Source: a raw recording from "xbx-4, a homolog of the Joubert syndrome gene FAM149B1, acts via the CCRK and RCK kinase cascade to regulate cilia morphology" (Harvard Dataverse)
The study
Xbx-4 is the worm homolog of the Joubert syndrome gene FAM149B1. The authors filmed GFP-tagged XBX-4 in sensory cilia of live wild-type and dyf-18 mutant worms; DYF-18 is the worm's CCRK kinase. The collection was made for kymographs and particle velocity measurements in amphid, phasmid and AWA cilia. It also holds recordings filed as not moving or discarded, so movement should not be assumed.

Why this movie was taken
It is one of several recordings of amphid cilia, in the head, in the dyf-18 mutant. Grey is XBX-4::GFP, expressed from the xbx-4 promoter (promoter and tag order inferred from the file name). Dendrites and tissue autofluorescence may also appear; no structure is labelled. Single plane, one channel, 257 frames 0.301 s apart, 0 to 77.0 s; full field 512 x 512 px, 0.133 µm per pixel. No stimulus is recorded; age, immobilisation and orientation are unknown. Contrast is fixed with gamma 0.5 and light smoothing, without bleach correction; bright spots may clip. The stack was probably motion-aligned, so shifting black edges and whole-image jumps or rotations may be artefacts.

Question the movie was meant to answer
Where is XBX-4::GFP in dyf-18 mutant amphid cilia, and does any of it move along them, and if so how fast?

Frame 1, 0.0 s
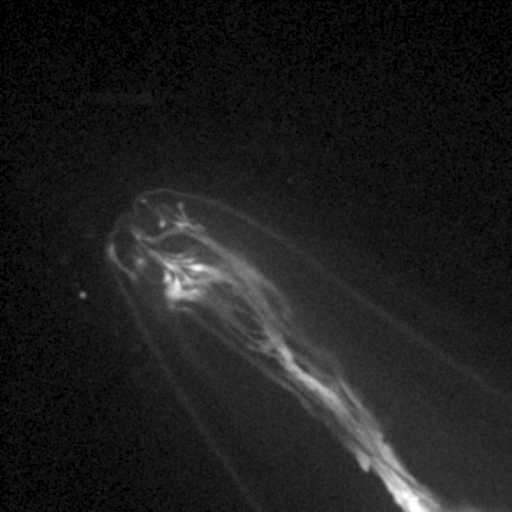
The amphids are paired sensory organs in the worm's head. Each contains 12 neurons that send dendrites forward to the nose, where most end in cilia; some cilia are exposed through a pore, and others are embedded in sheath glia. Cilia cannot make protein, so in C. elegans generally, kinesin-II and OSM-3 carry cargo from the ciliary base toward the tip and dynein returns it. In other work, DYF-18/CCRK activates the related kinase DYF-5, and losing either one elongates cilia, partly through altered transport and microtubule stability (PMC9391949). Without DYF-18, XBX-4 might be distributed differently or be carried differently, which this recording can test.

At the start, XBX-4::GFP is not confined to cilia. It extends through long, bundled fibres running back from the nose, which are probably dendrites, though autofluorescence may contribute. It is strong in a brush of short processes roughly 10 µm behind the nose tip, a plausible site for dendritic endings, ciliary bases and proximal cilia. Thinner, dimmer strands continue from there toward the nose, probably cilia, and a fainter group alongside may belong to the other amphid. Two wild-type recordings from the same collection also show long fibres, a bright fan of endings and strands converging on the nose, so this layout is not by itself a dyf-18 trait. The brush could reflect accumulation at bases, or simply many overlapping endings. One frame cannot show transport.

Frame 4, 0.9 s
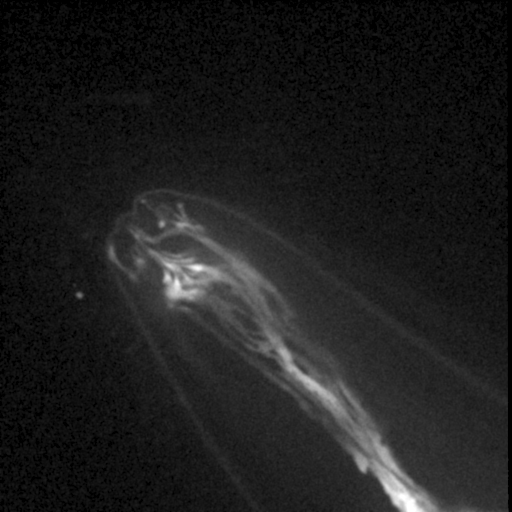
The XBX-4::GFP pool holds its place over this first 0.9 s. The brush of short processes, the strands reaching toward the nose and the dendrite-like bundle keep nearly the same pattern and relative brightness, and no discrete particle can be followed along any strand. In other C. elegans work, outbound motors run at about 0.5 µm/s (kinesin-II alone) to 1.2 µm/s (OSM-3), and returning particles at about 1.1 to 1.35 µm/s (PMC3112216). Taking 0.5 to 1.2 µm/s as a working range for IFT, a carried particle could have advanced about 0.5 to 1 µm, enough to resolve if it stood out from its surroundings. The interval is too short to call the protein immobile, though: movers could be hidden within the bright standing pool, or molecules could exchange without changing its outline.

What does move is probably the worm. A speck outside the head slides about 0.4 µm along with the image border, as expected if alignment has compensated for a small head shift. The rear of the bundle also shifts about 0.3 µm relative to the nose, suggesting slight flexing rather than transport.

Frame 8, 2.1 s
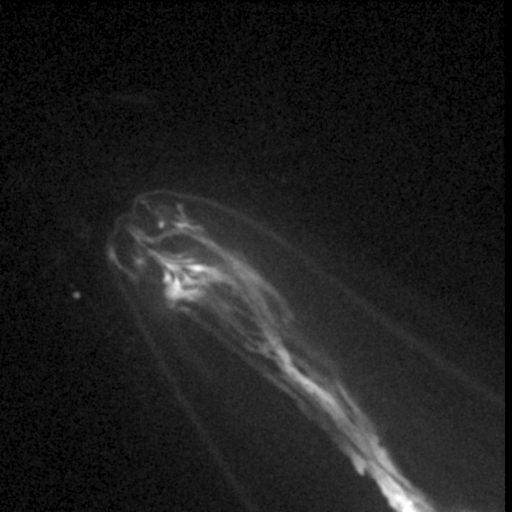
XBX-4::GFP still shows no resolvable transport. Over these 1.2 s, the brush near the nose and the strands ahead of it keep the same pattern of bright and dim stretches, and no spot advances along a strand in either direction. At the speeds cited earlier, 2.1 s of recording would give a particle about 1 to 2.5 µm of travel. The amphid cilia therefore probably carry no bright, well-separated XBX-4 particles in this plane so far. Small or dim carriers could still be lost among overlapping processes, and freely diffusing protein would leave the same steady pattern.

The head is still flexing slightly. Relative to the brush, the rear dendrite-like bundle and body outline shift by roughly 0.4 µm, mostly sideways, about as far as the outside speck and image border. Alignment apparently holds the front of the head fixed, brush included, while it moves slightly against a nearly stationary rear. The fibres shift together with their texture intact, which supports tissue movement over cargo flow.

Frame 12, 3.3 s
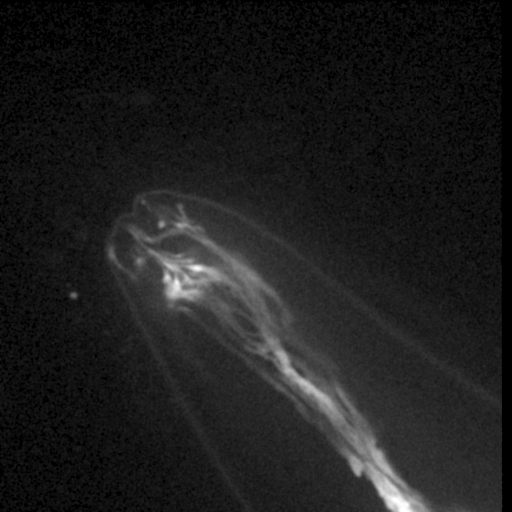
XBX-4::GFP remains in a standing distribution, with no resolvable transport over these 1.2 s. The brush of processes and the strands ahead of it keep their pattern. More informative are two compact spots near the nose, one on either side of the strands, which are isolated enough to track. Both stay put, whereas a particle at wild-type IFT speeds would have moved about 0.6 to 1.4 µm if its path lay in this plane. These spots are therefore probably fixed pools or processes seen end-on rather than cargo in transit. They may not belong to amphid cilia, so they do not rule out transport there.

The slow flexing continues: the rear dendrite-like bundle shifts about 0.5 µm relative to the nose, while the outside speck shifts about 0.4 µm. The fibres keep their texture and spacing, so this still looks like head movement rather than XBX-4 flowing along dendrites.

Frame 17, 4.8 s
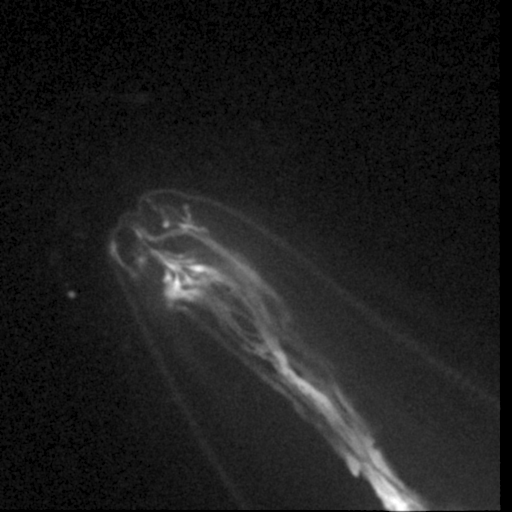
The front of the nose moves back by about 0.5 µm relative to the brush of XBX-4::GFP-rich processes, building up steadily from about 3.5 s. The lip outline, the spot beneath it, the small forked process behind that spot and the front ends of the strands all shift together, the lip more sideways than the others, so this is tissue movement, probably a slight retraction or tilt of the nose, not cargo transport. The outside speck and the rear bundle also keep sliding, by a further 0.4 µm, so the front of the head has now been displaced by almost 1.5 µm since the start, with the rear lagging behind it.

The spot beneath the lip stretches out, and a thin process becomes visible running forward from it. It is therefore probably a bend or ending of a neuronal process tilting into the plane, rather than a free particle.

XBX-4 itself still shows no resolvable transport along the strands, and the brush keeps its pattern. Nose movement of this size could mimic slow transport in a kymograph, so real movers must be judged against their own cilium.

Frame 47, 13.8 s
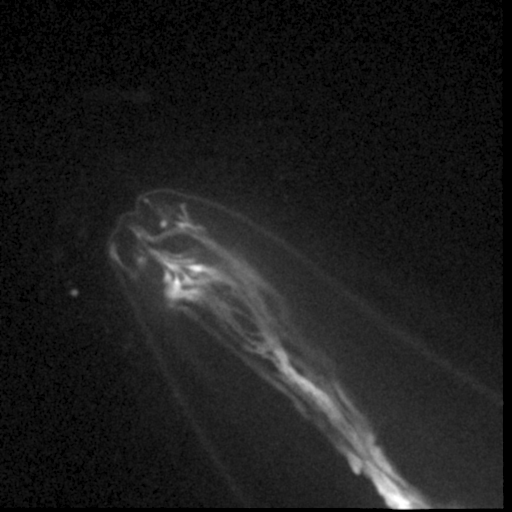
XBX-4::GFP keeps a standing distribution over these 9 s. The brush, the strands ahead of it and the uneven stretches along the dendrite-like bundle stay in place, with no clear build-up or depletion. This extends the test to slow carriers: even at 0.1 µm/s a bright patch would have shifted about 0.9 µm along its process, and none does. At the speeds cited earlier, cargo could cross most or all of a typical amphid cilium of about 7 µm in this time. Most visible XBX-4 is therefore probably retained, or replaced as fast as it leaves. Dim, fast carriers remain possible.

The head first draws back slightly further, by about 0.4 µm relative to the outside speck until about 7 to 10 s, and then starts to return. The nose ends about 0.4 µm forward relative to the brush, largely reversing its earlier retraction. The lip, its spot and the forked process move together, and the spot becomes compact again, supporting a process tilting through the plane. The rear bundle swings back sideways by about 0.4 µm late in the interval, consistent with gentle head flexing, although a slight alignment rotation, visible at the image border, could add up to about 0.2 µm.

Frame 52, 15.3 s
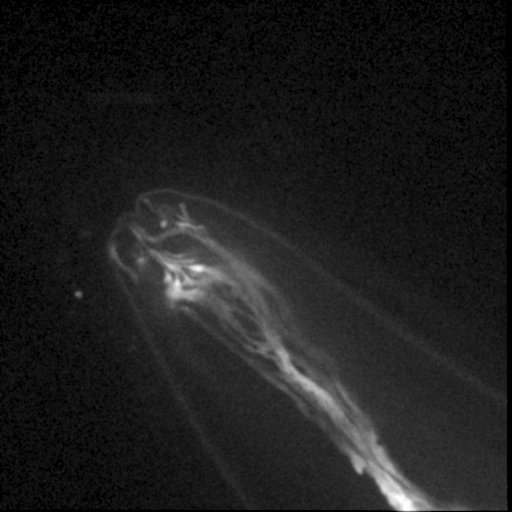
XBX-4::GFP stays in place again: the brush, the strands ahead of it and the two isolated spots near the nose keep their positions relative to one another. No spot advances along a strand, although wild-type IFT would cover about 0.7 to 1.8 µm in this 1.5 s. This adds to the case for a mostly standing pool without bright, separable carriers, but still cannot exclude dim ones.

The worm itself keeps moving gently. The speck outside the head and the image border slide rearward by roughly 0.5 µm, so the head probably crept forward by about that much before alignment. The rear dendrite-like bundle swings about 0.3 µm relative to the brush, mostly sideways and with its fibre texture intact, so it probably followed the nose only partway, through slight flexing. That creep, near 0.35 µm/s, approaches the speed of slow IFT, so uncorrected head movement could pass for transport.

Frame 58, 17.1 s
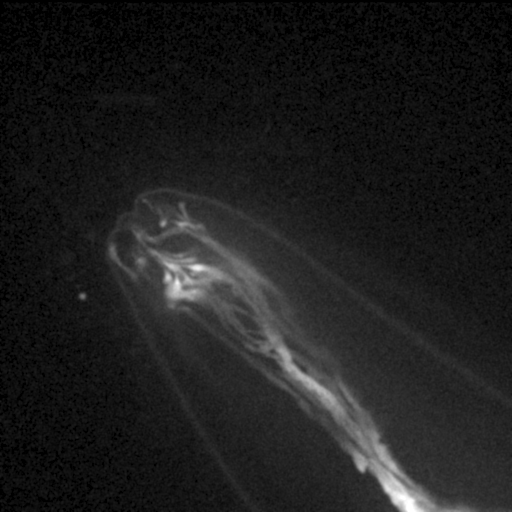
XBX-4::GFP still shows no resolvable transport in the cilia-like strands. Over these 1.8 s, the brush and the strands ahead of it keep their pattern, and no bright spot advances, although wild-type IFT would cover about 0.9 to 2.2 µm. The standing pool therefore persists, without telling us whether individual molecules are held or exchanging.

The head continues its slow forward creep. The outside speck slides rearward by about 0.6 µm and the image border by a similar amount, gradually and in the same direction as in the previous interval, so alignment is probably compensating for sustained movement near 0.35 µm/s. The rear dendrite-like bundle shifts about 0.4 µm relative to the brush, fibres and side bump together. This fits dendrites lagging passively as the front tissue advances or bends, rather than XBX-4 moving along them. The spot beneath the lip lengthens slightly again, consistent with its process tilting through the plane.

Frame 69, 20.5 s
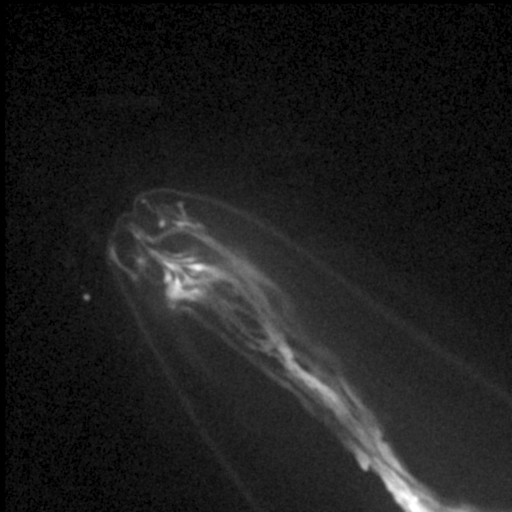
XBX-4::GFP keeps its standing distribution for another 3.4 s. The bright, finger-like processes of the brush and the strands ahead of it match the earlier pattern, and no spot can be followed along them, although wild-type IFT would carry cargo about 1.7 to 4 µm. Any regular traffic in these dyf-18 cilia is therefore probably too dim or crowded to separate from the resident pool. That pool could still exchange molecule by molecule.

The worm's forward creep seems to slow: the outside speck slides only about 0.5 µm rearward, near 0.15 µm/s. The rear head now also swings slightly sideways relative to the brush. Both body outlines and the dendrite-like bundle shift the same way by roughly 0.4 to 0.7 µm, with the side bump keeping its place on the bundle. This fits gentle bending, or a small alignment rotation, rather than XBX-4 flow. The spot beneath the lip becomes compact again, further supporting a process tilting through the plane.

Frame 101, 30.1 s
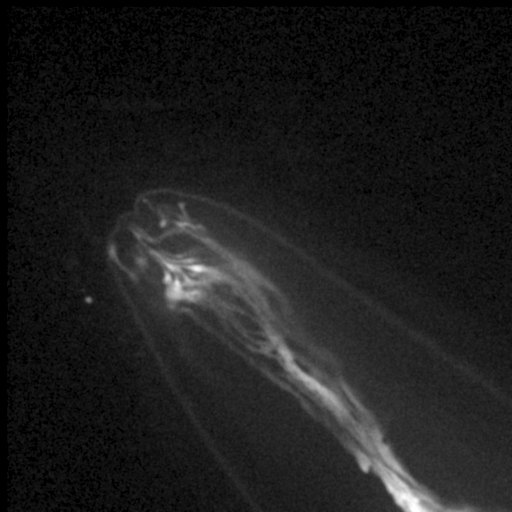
XBX-4::GFP is still in a standing distribution after another 9.6 s. The fingers of the brush, the strands ahead of it and the branching fibres behind keep their pattern, with no patch advancing and no visible build-up toward the strand ends. Drift as slow as 0.05 µm/s would have moved a distinct patch about 0.5 µm, so bulk creep of the bright pools is unlikely. By now, 30 s would allow a round trip through a typical amphid cilium at wild-type IFT speeds. The visible pool is therefore either largely retained or near a balance of arrival and departure; dim traffic within it could produce either picture.

The worm is quieter: the outside speck and image border slide only about 0.3 to 0.45 µm, roughly 0.04 µm/s. The rear bundle and its side bump stay within about 0.15 µm of their place relative to the brush, so the head has almost stopped flexing, and this is the steadiest stretch so far for judging transport. The spot beneath the lip lengthens slightly into its forward-running process once more, as expected for a process tilting through focus.

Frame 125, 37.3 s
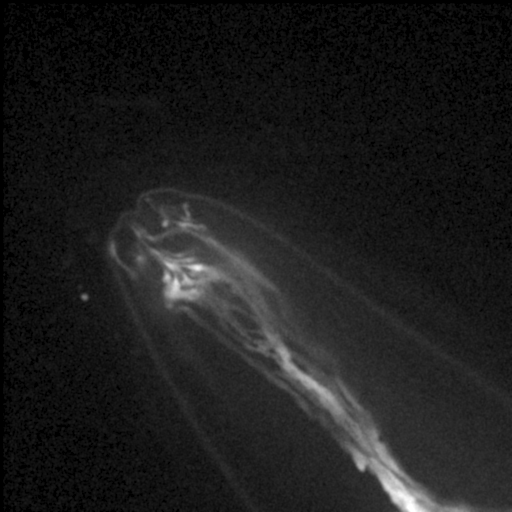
XBX-4::GFP keeps its standing distribution for another 7.2 s. The fingers of the brush, the strands ahead of it and the branch points where fibres join the dendrite-like bundle keep their pattern, and no spot advances along a strand, although wild-type IFT would cover about 3.6 to 8.6 µm. This adds duration rather than a new kind of evidence: the resident pool is still either retained or balanced by exchange, and dim carriers could remain hidden in it.

The worm's movement reverses. The outside speck and image border, which had been sliding rearward, now shift forward by about 0.5 to 0.6 µm, mostly in the last 3 s, so the head has probably drawn back slightly. Relative to the brush, the forked process moves back about 0.5 µm and the lip about 0.2 µm, while the rear bundle and its side bump shift about 0.4 µm, partly toward the nose. This fits slight shortening with some bending, perhaps from weak muscle activity, rather than XBX-4 flow; the image border stays level, so alignment rotation is unlikely.

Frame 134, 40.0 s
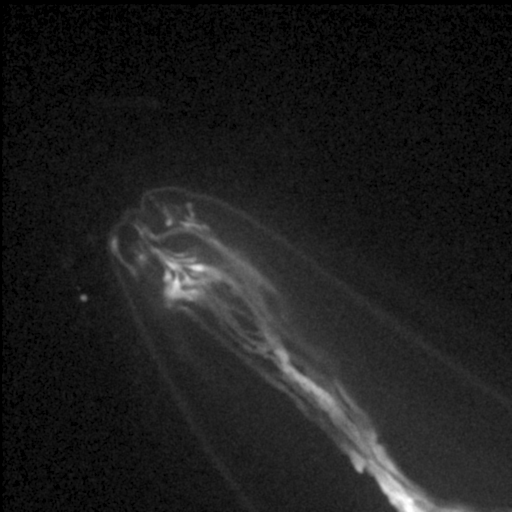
The head is bending gently, while XBX-4::GFP keeps its standing distribution. The lip, the forked process and the front ends of the strands shift about 0.5 µm relative to the brush. The rear dendrite-like bundle, its side bump and the body outlines swing the opposite way, gradually, by roughly 0.5 µm or somewhat more. The head thus appears to pivot around the brush that alignment holds steady. The speck outside barely shifts and the image border stays level, so alignment rotation is now a less likely explanation than a real swing, perhaps from weak, uneven muscle tone. The spot beneath the lip lengthens again into its forward-running process, as expected if the bend also tilts it through focus.

Within the brush and the strands ahead of it, the pattern is unchanged, and no spot advances along a process, although wild-type IFT would cover about 1.4 to 3.2 µm. The resident pool therefore travels with its tissue, with any dim traffic still unresolved.

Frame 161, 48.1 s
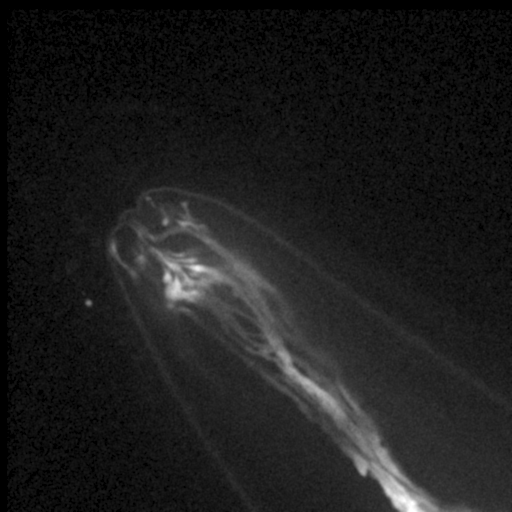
The head lengthens slightly along its axis and probably tilts, while XBX-4::GFP shows no resolvable transport. The forked process and the spot near it move about 0.5 µm toward the nose relative to the brush, whereas the rear dendrite-like bundle and its side bump move about 0.7 µm backward. The outside speck and image border slide rearward about 0.9 µm, so the worm has resumed its forward creep, near 0.1 µm/s. This looks like relaxation or extension after the brief retraction, with dendrites following passively.

The strand along the underside of the brush gradually loses definition at its front, and gaps between the lower fingers blur, while the fibres on the opposite side stay clear. A small tilt or roll carrying these processes out of the focal plane explains this better than XBX-4 leaving them. No spot advances along the strands, although wild-type IFT would cover about 4 to 10 µm. The shifting focus makes dim carriers still harder to exclude.

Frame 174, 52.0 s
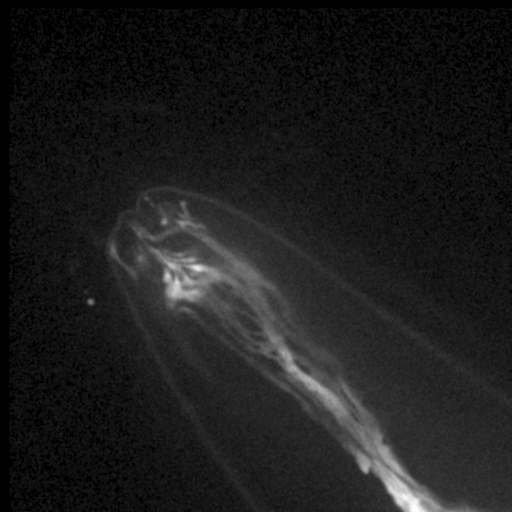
The worm keeps creeping forward and slightly bending its head, while XBX-4::GFP stays in a standing distribution. The speck outside and the image border slide rearward by about 0.3 µm, close to the previous 0.1 µm/s. The forked process edges about 0.2 µm noseward relative to the brush, while the rear dendrite-like bundle and its side bump swing sideways by about 0.4 µm, with almost no movement along their length, and the body outlines swing the same way. The lengthening of the last interval has therefore largely stopped, and what continues is gentle bending.

The isolated spot on the brush side of the nose fades and blurs without any spot leaving it, and the adjoining inner lip contour weakens too. Meanwhile, the brush's upper fingers stay crisp. Such local loss fits tissue tilting out of focus better than bleaching or export of XBX-4.

No spot advances along the brush or strands, although wild-type IFT would cover about 2 to 4.7 µm. Dim carriers remain possible, especially where processes have defocused.

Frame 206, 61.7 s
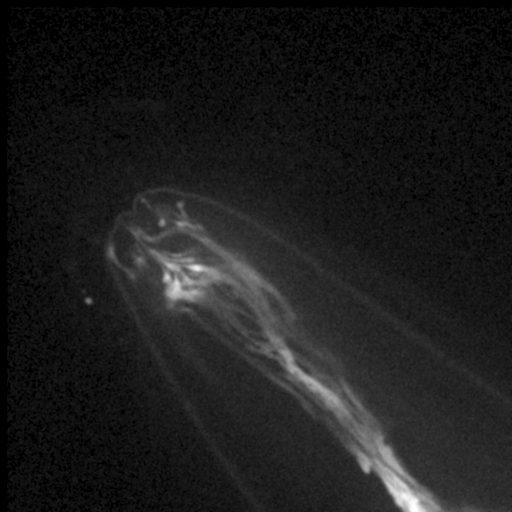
The head is again shifting gently through the focal plane, while XBX-4::GFP keeps its standing distribution. A curved, dendrite-like fibre flanking the main bundle behind the brush gains definition, mostly after 58 s. It sharpens along its length with no bright front advancing, so tilt or roll into focus explains this better than XBX-4 arriving. The isolated spot on the brush side of the nose, which had faded by 52 s, becomes sharper again in place, supporting the earlier reading of defocus rather than bleaching or export.

The forward creep gives way to slight retraction: the outside speck and image border shift forward by about 0.3 µm. The lip and forked process swing about 0.3 µm relative to the brush, whereas the rear bundle and its bump end only about 0.2 µm from where they were.

No spot advances along the strands, although wild-type IFT would cover about 5 to 12 µm, longer than many amphid cilia. Dim or crowded carriers remain possible.

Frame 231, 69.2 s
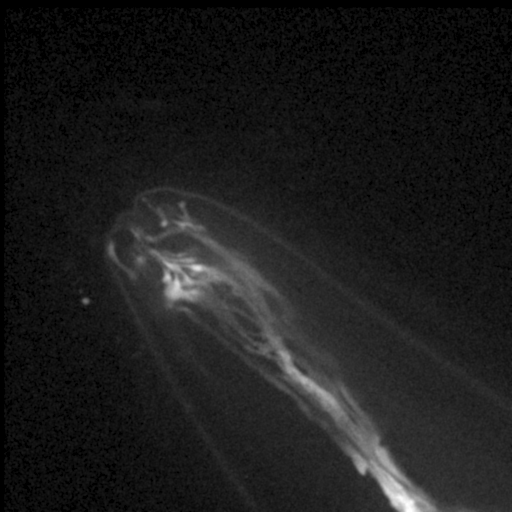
The head keeps drawing back slightly and bending, while XBX-4::GFP holds its standing distribution. The outside speck and image border shift forward by a further 0.3 to 0.4 µm, continuing the retraction. Relative to the brush, the rear dendrite-like bundle, its side bump and both body outlines swing to the same side by about 0.5 µm, so the whole head flexes and carries its dendrites along.

The bend probably also tilts tissue through the focal plane. The curved fibre flanking the bundle, which had sharpened after 58 s, blurs again, mostly near the end, without a patch leaving along it. This reversal strengthens the focus explanation over XBX-4 arriving and departing. The spot beneath the lip again lengthens into its forward-running process.

No spot advances along the brush or strands, although wild-type IFT would cover about 3.8 to 9 µm. Retention and balanced exchange remain indistinguishable, and dim carriers could still be hidden.

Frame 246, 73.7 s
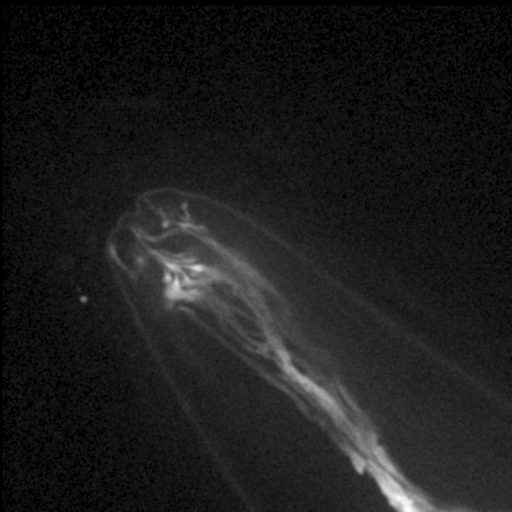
The head continues to draw back and now shortens slightly, while XBX-4::GFP keeps its standing distribution. The outside speck and image border shift forward by about 0.4 µm, so the retraction goes on near 0.1 µm/s. Relative to the brush, the forked process moves back about 0.2 µm, while the rear dendrite-like bundle and its side bump move about 0.35 µm, mostly toward the nose, together with the nearby body outline. This is opposite to the lengthening seen by 48 s and fits mild muscle shortening with some bending, although muscle itself is not visible here.

The lip contour sharpens between the two nose lobes, so the nose has probably tilted a little through focus as well.

No spot advances along the brush or strands, although wild-type IFT would cover about 2.2 to 5.4 µm. The pool moves only with its tissue; dim carriers and molecular exchange remain untested.

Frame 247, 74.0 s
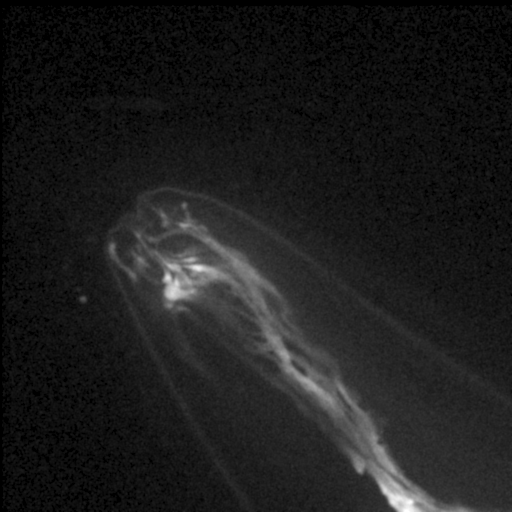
The focal plane abruptly samples a different depth of the head, so different XBX-4::GFP-containing processes come into view within a single 0.3 s frame. The fibres along the underside, including the rungs joining the dendrite-like bundle, blur out. On the opposite side, fibres sharpen and a gap opens within the bundle. These changes span more than 15 µm at once, whereas wild-type IFT would cover only about 0.1 to 0.4 µm, so transport cannot explain them.

The body outlines and bundle barely shift sideways, and the speck outside the head dims too. A focus step or displacement of the whole sample in depth is therefore more likely than a muscle-driven roll, though a twitch could contribute.

The brush's lower part now looks like a compact, bright mass, and the brush-side nose spot becomes an elongated process. Neither shows XBX-4 accumulating; they are probably other levels of the same standing pool. Kymographs should not be read across this step.

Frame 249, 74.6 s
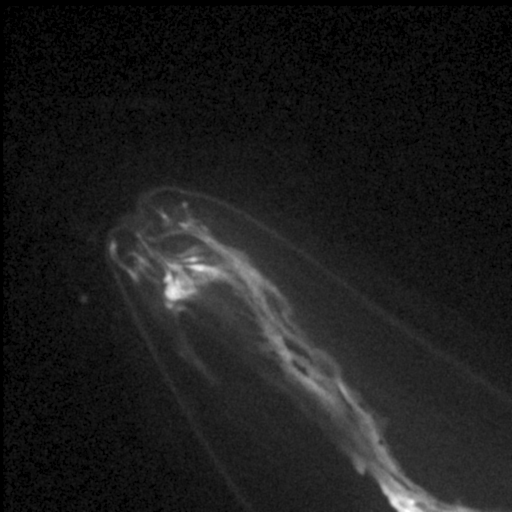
The focal plane keeps moving through the head, so a deeper or shallower set of XBX-4::GFP-containing processes replaces the previous one. Fibres and rungs along the underside of the dendrite-like bundle fade progressively. On the opposite side, a second dark gap opens and a rounded outline about 4 µm across sharpens, perhaps a looping process or the edge of a cell. A thin strand behind the lower brush also gains definition along its length, with no front advancing along it.

Wild-type IFT would cover only about 0.3 to 0.7 µm in this time, so transport cannot redraw these structures. The speck outside the head dims further, from about half to about a quarter of its earlier brightness, while the body outlines hardly move, which favours depth displacement of the whole sample or a focus change over a roll of the worm. The largest part of the change came in the first frame, and it is slowing by now.

The brush stays bright, with no resolvable carrier, but this interval cannot test XBX-4 movement.

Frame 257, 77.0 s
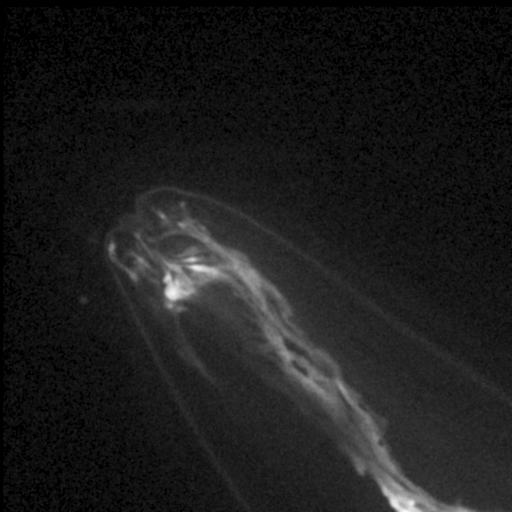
The head settles at its new depth, so this last stretch gives a brief test of a second set of XBX-4::GFP-containing processes. The gaps in the dendrite-like bundle, the rounded outline beside it and the bright brush keep their pattern for 2.4 s. No spot advances along a strand, although wild-type IFT would cover about 1.2 to 2.9 µm. The standing pool is therefore not peculiar to the first plane, though this sample is short.

The worm is almost still: the lip, the bundle and the rounded outline stay within about 0.15 µm of their place relative to the brush, and the forked process edges forward by no more than that. The thin strand behind the lower brush can now be traced nearly to it, probably because the last of the depth change brought it into focus.

Over 77 s, XBX-4::GFP is found in the brush, probable cilia and dendrite-like fibres, without a carrier whose speed could be measured. Retention, balanced exchange and dim transport remain possible. Two wild-type recordings from the same collection show the same compartments and no clear track either, so nothing here can be assigned to loss of DYF-18.

